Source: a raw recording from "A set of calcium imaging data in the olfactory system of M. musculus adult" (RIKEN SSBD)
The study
In vivo two-photon GCaMP imaging at several levels of the adult mouse olfactory system, comparing activity during nasal airflow (natural breathing, artificial sniffing or continuous flow) and during odors at several dilutions.

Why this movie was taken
It is one trial of a series pairing octylamine 1:100 with periodic or continuous airflow; its caption says periodic, one artificial sniff per 0.6 s. Odor, dilution and airflow are inferred from file labels (airflow also from the series' signals). The tissue is olfactory bulb, mitral/tufted cells, inferred to be their dendrites in glomeruli. GCaMP (variant not recorded) brightens when calcium rises. Both panels show the same 509 x 24 µm strip, 0.66 µm per pixel, enlarged 3x. Top: gray fluorescence, fixed contrast. Bottom: dF/F against the mean of 47-52 s: black no change, red +30%, yellow +80%, white +150% or more, blue -25%, cyan -50%. The 207 frames, 0.106 s apart, are each the mean of 3 scans and cover 47.0-68.8 s of a 76 s recording. Stimulus and sniff times are not recorded; odor onset near 54 s is inferred from sampled trials of the series. There is smoothing, but no motion, bleaching or detector-offset correction.

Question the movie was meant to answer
Does fluorescence along the strip change with the airflow cycle or around the inferred odor time, and if so where, when and in which direction?

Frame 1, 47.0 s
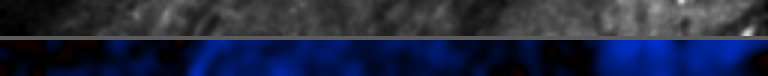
Mitral and tufted cells, the output neurons of the olfactory bulb, are probably what is filmed here, through GCaMP in their dendrites. Each sends an apical tuft into one glomerulus, where it receives glutamate from the axons of sensory neurons that share one odorant receptor, and where local interneurons restrain both the axon terminals and the tuft. Known from other work, sniffing delivers odor in pulses, and some sensory neurons also respond to the pressure of airflow itself, so glomeruli can follow the sniff rhythm even without added odor. The trial asks how that rhythm, one artificial sniff per 0.6 s, combines with octylamine, which may excite some glomeruli and suppress others.

At 47.0 s, about 7 s before the inferred odor onset, calcium in part of the tissue sits moderately below its own pre-odor average. The decrease fills a sharply bounded territory about 100 µm wide in the bright neuropil near one end, about the size of a glomerulus, and more weakly a broader central stretch that may hold several. The neuropil between them is near baseline, so the dip is not uniform. These tufts may be between sniff-driven calcium rises, but a single frame cannot separate that from slow drift or tissue motion.

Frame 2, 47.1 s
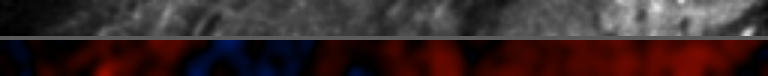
Calcium probably rises steeply in several groups of mitral/tufted dendrites within about 0.1 s. The bright glomerulus-sized territory swings most, from roughly 15-20% below its pre-odor average to 10-20% above it. The neuropil beside it climbs too, but from near baseline, so its swing is smaller. In the central stretch the tufts differ: some rise above average, while a patch about 80 µm wide stays slightly low, perhaps because its input is weaker, later or more inhibited.

This speed makes slow drift an unlikely cause. It suits a sniff-locked volley, in which sensory axons release glutamate and the depolarized tufts admit calcium through NMDA receptors and voltage-gated channels. With odor not expected until about 54 s, airflow itself would be the likely drive. The bright territory's interior rises as well as its edges, which argues against a purely sideways shift, but a focus shift remains possible. Repetition every 0.6 s would support sniff coupling, though breathing-linked motion could also recur.

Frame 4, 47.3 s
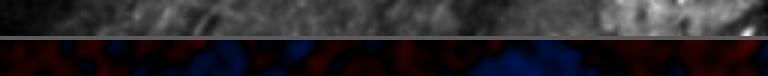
Calcium in the bright, glomerulus-sized territory probably peaks and then quickly falls. It climbs further to nearly 20% above its pre-odor average by 47.2 s, then drops to within a few percent of it about 0.1 s later. The neighboring neuropil turns earlier: its modest rise is already fading by 47.2 s, and by 47.3 s much of it lies slightly below average. The low central patch recovers briefly, then partly dips again.

If these are neural signals, the two neighbors follow the airflow with different timing, as expected when their tufts receive axons from different receptor types. Fading sensory input, calcium extrusion and perhaps periglomerular inhibition would end each rise. The fall is fast for many GCaMPs but possible for a quick variant, starting from the deep trough at 47.0 s. Fine processes keep their places to within about 0.2 µm through the peak, so sideways motion contributes little; a focus change is harder to exclude, and one rise and fall cannot establish sniff locking.

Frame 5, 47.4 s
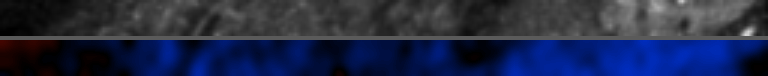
Calcium probably falls together across most of the imaged mitral/tufted dendrites, as if several glomeruli enter the low phase of one cycle. The bright glomerulus-sized territory drops from slightly above its pre-odor average to roughly 15-20% below it in about 0.1 s. The neighboring neuropil, already low at 47.3 s, sinks to a similar level, so it still leads the fall. That stagger argues against a uniform loss of light. The central tufts dip less and unevenly; the dim tissue at the far end does not follow, but it has too little fluorescence to show a small dip reliably.

Weaker sensory input, calcium extrusion and shared periglomerular inhibition could all contribute. But so fast and broad a drop strains many GCaMPs' decay. Fine bright spots in the bright territory dim without moving sideways, so lateral motion is unlikely there, while a breathing-linked focus shift remains plausible. This low phase is wider than that at 47.0 s and begins only about 0.4 s later; the tufts may not yet have reached their lowest point, so the interval does not establish a 0.6 s rhythm.

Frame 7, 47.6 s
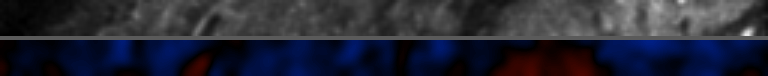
Calcium in neighboring glomerular tufts probably begins another upswing, in the same order as before. The neuropil beside the bright territory turns first: its fall has stopped by 47.5 s, at about 10% below its pre-odor average, and by 47.6 s much of it is about 5% above. The bright territory meanwhile falls further, to about 25% below average at 47.5 s, before rebounding to within about 10% of it.

This lead and lag suits tufts whose sensory axons respond at different moments of one sniff, or which are inhibited for different lengths of time. The present pattern also resembles 47.0 s, about 0.6 s earlier, with the bright and central tufts low and the neighbor near or above average. That fits the sniff period, but it is one repeat. The staggered order argues against uniform dimming. A sharp-edged process rises slightly against its surroundings without moving sideways, so a small focus change, or calcium of its own, may add to the pattern.

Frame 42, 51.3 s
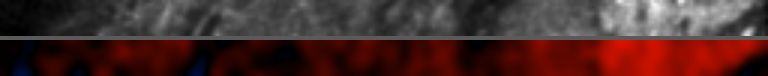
Mitral and tufted dendrites are still cycling about 3.7 s later, with no sustained calcium change before the inferred odor time. In the bright glomerulus-sized territory, calcium peaks a little over 20% above average at 50.8 s, bottoms about 20% below at 51.1 s, and by 51.3 s is back to a little over 20% above. The cycle lasts 0.60 s, and trials of the same series with continuous airflow lack it before odor, so the rhythm depends on the pulsed airflow.

The staggered order also persists, with the neighboring neuropil leading the bright territory by about 0.05 s. It is already slightly low at 50.9 s and recovers first, by 51.2 s, while many central tufts remain raised at 50.9 s. The low central patch I attributed partly to weak input may therefore simply run slightly later. Such reproducible delays probably reflect differing receptor-neuron input and local inhibition. Spots in the bright territory stay in place as they dim, and an oblique process departs from its surroundings irregularly rather than in step with the sniff, which weakens the motion account. An airflow-locked focus shift would still repeat.

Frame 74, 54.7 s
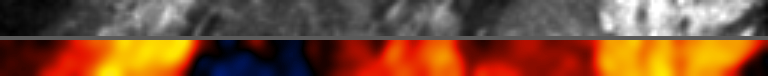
Octylamine has probably reached the olfactory epithelium, and selected glomeruli now drive their mitral/tufted tufts well beyond the airflow rhythm. Until 54.4 s the tissue still cycles, from a broad trough at 54.1 s to a modest peak, with the neuropil beside the bright territory again recovering first. The bright territory then falls only to baseline at 54.5 s, is about 20% above average at 54.6 s and reaches roughly 65-75% at 54.7 s, when its rhythm predicts a trough. A territory toward the opposite end jumps to about 80%, and part of the central tufts to about 40-50%.

Such patchiness fits glomeruli whose receptors differ in their affinity for octylamine. Spots brighten in place and the increases far exceed earlier swings, so motion alone is an unlikely cause. A patch about 75 µm wide remains slightly low, but a low phase is due there, so this does not yet show odor-evoked inhibition. Persistence over further sniffs would strengthen the odor reading.

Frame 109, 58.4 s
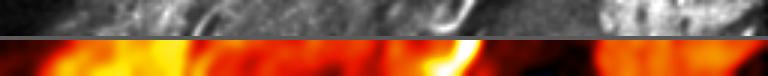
Octylamine still excites selected glomeruli nearly 4 s after its first visible effect, but one neighbor answered only at onset. The neuropil beside the bright territory shot to about 110% above average at 54.9 s, just after the bright territory, and lost it all by 55.8 s; since then it has cycled only about 10% either side of average. Its receptor probably does detect the odor, and quick adaptation, falling glutamate release or lateral inhibition then cancels the drive.

The opposite-end territory instead keeps cycling between about 40% and 85-100% above average, and the bright territory between about 10% and 55-65%. This 0.6 s rhythm also appears during odor in trials with continuous airflow, so pulsed odor alone can pace it.

The patch that was low at 54.7 s surged to about 90% at 55.0-55.2 s and now cycles about 25-65% above average, some 0.15 s behind the bright territory. Its earlier dip was therefore delay, not lasting inhibition or slow build-up.

A hooked process brightens from 55.3 s to 150% or more and stays bright throughout the sniff. It may be a dendrite of a cell firing so persistently that calcium is not cleared between sniffs. It does the same in the continuous-airflow trials, so a chance focus shift is unlikely.

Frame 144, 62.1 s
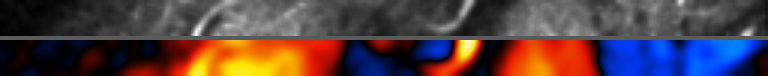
Octylamine has probably left the nose, and the odor pattern has inverted. After a tenth odor-paced peak at 60.3 s, the opposite-end tufts collapse from about 80% above average to baseline by 61.0-61.1 s. The bright territory, still peaking near 50%, drops below average at 60.8 s and lies 40-45% below from 61.2 to 61.9 s, its sniff cycle nearly flattened, before easing to about 25% below at 62.1 s. The same abrupt end in trials with continuous airflow favors odor removal over adaptation.

As these tufts fall, the neighboring neuropil jumps to about 65% above average at 60.9 s, then follows each sniff with shrinking peaks, about 40% by 62.1 s. The central stretch surges to about 90% at 61.0 s and stays some 40-65% above. Neither jumps this way under continuous airflow, so sniff-driven input, perhaps released from odor-evoked inhibition, probably supplies these bursts. In other mice, post-odor activity also inverts the odor response (PMC13066794). The bright territory's suppression could be after-hyperpolarization, inhibition or reduced glutamate input, which elsewhere nearly always accompanies suppressed mitral/tufted calcium (PMC8059884).

Opposite changes in adjacent glomeruli argue against bleaching or lateral drift. The hooked process stays about 100% above, and the dip beside it recurs in other trials, as suppressed tufts would.

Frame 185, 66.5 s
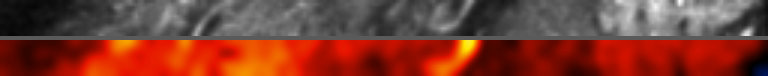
The odor-linked contrast has largely dissolved, and most mitral/tufted tufts now ride the sniff rhythm on a raised calcium level. The bright territory recovers over several sniffs: its peaks climb from about 25% below average at 62.1 s to 18% above at 63.4 s and 42% at 66.4 s, while its troughs rise to about 5-10% below at 66.1 s. Its suppression was therefore temporary, as returning glutamate input or fading inhibition would allow. The neighboring neuropil spans roughly 0-35% and again peaks first, by about 0.04 s. The central stretch has eased to about 30-60%, and the hooked process stays brightest.

The opposite-end tufts climb gradually from near baseline at 62 s to about 25% above by 64.5 s. Before odor they peaked with the bright territory, but now they peak about 0.23 s later, as at 66.0-66.1 s, near its trough. Odor has thus left the order of the adjacent pair intact but delayed this territory within the sniff, perhaps by early inhibition or slower input.

In trials with continuous airflow the same territories also rise after odor, without sniff cycling, which favors post-odor rebound or increased excitability over a chance focus shift. Still, spots that were faint at 62.1 s have appeared toward the opposite end, so a change of focus may add to it there.

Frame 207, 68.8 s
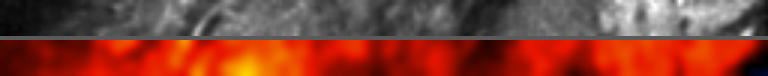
The mitral/tufted tufts end the clip still following the sniff, on a calcium level that has not returned to its pre-odor average. Over about 0.6 s the bright territory swings from roughly 40% above average at 68.2 s to about 5% below at 68.5 s, and is back near 40% by 68.7 s. That swing is about as large as before the odor but shifted upward, as if sniff-driven input were intact on top of lingering excitation or a slow focus change.

The neighboring neuropil again recovers slightly earlier, while the tufts toward the opposite end, with small patches near 80%, peak at 68.4-68.5 s, about 0.24 s after the bright territory and almost in antiphase. Uniform dimming cannot produce this; differing receptor-neuron timing and local inhibition could, though this territory has kept its post-odor delay rather than returning to its earlier timing.

The hooked process, near 80% or more at 66.5 s, has faded to about its surroundings' level or below by 68.7 s. Its calcium has probably been cleared at last: in the continuous-airflow trials it fades over similar seconds, so loss of focus is the weaker account. Nearby tufts stay raised, so its fading does not reflect a general return to baseline.

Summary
Mitral/tufted dendrites probably receive sniff-timed glutamate from receptor-specific sensory axons, while local interneurons shape each glomerulus's response. From 47.0 to 54.4 s their calcium cycled every 0.60 s without added odor, with swings up to about 25% in the bright glomerulus-sized territory and the neighboring neuropil leading by about 0.05 s. From 54.6-54.7 s, octylamine probably raised calcium in selected tufts. The neighbor burst to about 110% at 54.9 s but was back near baseline by 55.8 s; the bright and opposite-end territories gave about ten pulsed peaks that weakened slightly, and a hooked process stayed bright between pulses. The pattern collapsed near 60.7-61 s, as in two trials with continuous airflow, which favors odor removal over adaptation.

It then inverted. The bright territory lay 40-45% below its pre-odor average at 61.2-61.9 s, while its neighbor (about 65% at 60.9 s) and part of the central stretch (about 90% at 61.0 s) jumped. The opposite-end tufts rose again gradually from about 62.5 s. Sniff cycling continued on a raised level to 68.8 s, most likely through rebound or greater excitability, with some focus change possible.

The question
Yes, fluorescence changes in both ways, but the movie answers only partly what causes this. Cycling at the artificial-sniff period appears across most of the strip before odor and is absent in the continuous-airflow trials, so pulsed airflow drives it. During odor those trials also cycle at 0.6 s, so pulsed odor delivery may pace the response. Around the inferred odor time, fluorescence rises at both ends and part of the center (54.7 s), then in the neighbor and the rest of the center (54.9-55.2 s). Clear decreases follow odor, mainly in the bright territory (60.8-62.6 s), before broad elevation (66.5-68.8 s). Without stimulus and sniff times or an odor-free control, causes remain inferred.

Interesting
1. Adjacent territories trade roles: the neighbor answers odor onset, falls silent, then bursts at odor end as the bright territory is suppressed. Inverted post-odor activity is known in mouse bulb (PMC13066794). The contrast is fairly certain, its mechanism not; the neighbor's end burst is missing under continuous airflow, so sniff drive freed from inhibition is a good guess. Repeated trials, glutamate imaging and local GABA-receptor block could test it.

2. The adjacent pair keeps its order within the sniff before and after odor, but the opposite-end tufts go from in step with the bright territory to about 0.24 s behind. Altered inhibition or input delay could cause this. I am confident of the shift in this trial, less of its neural origin. Recording the sniff, varying its rate and imaging axon terminals alongside a red marker would help.

3. Calcium toward the opposite end returns to baseline, then climbs for about 2 s into a second raised phase. It climbs with continuous airflow too, so it needs no sniff pulses and a chance focus shift is less likely; rebound or recurrent excitation is my moderate-confidence reading. Volumetric imaging with odor-free trials, and longer recordings, could decide.

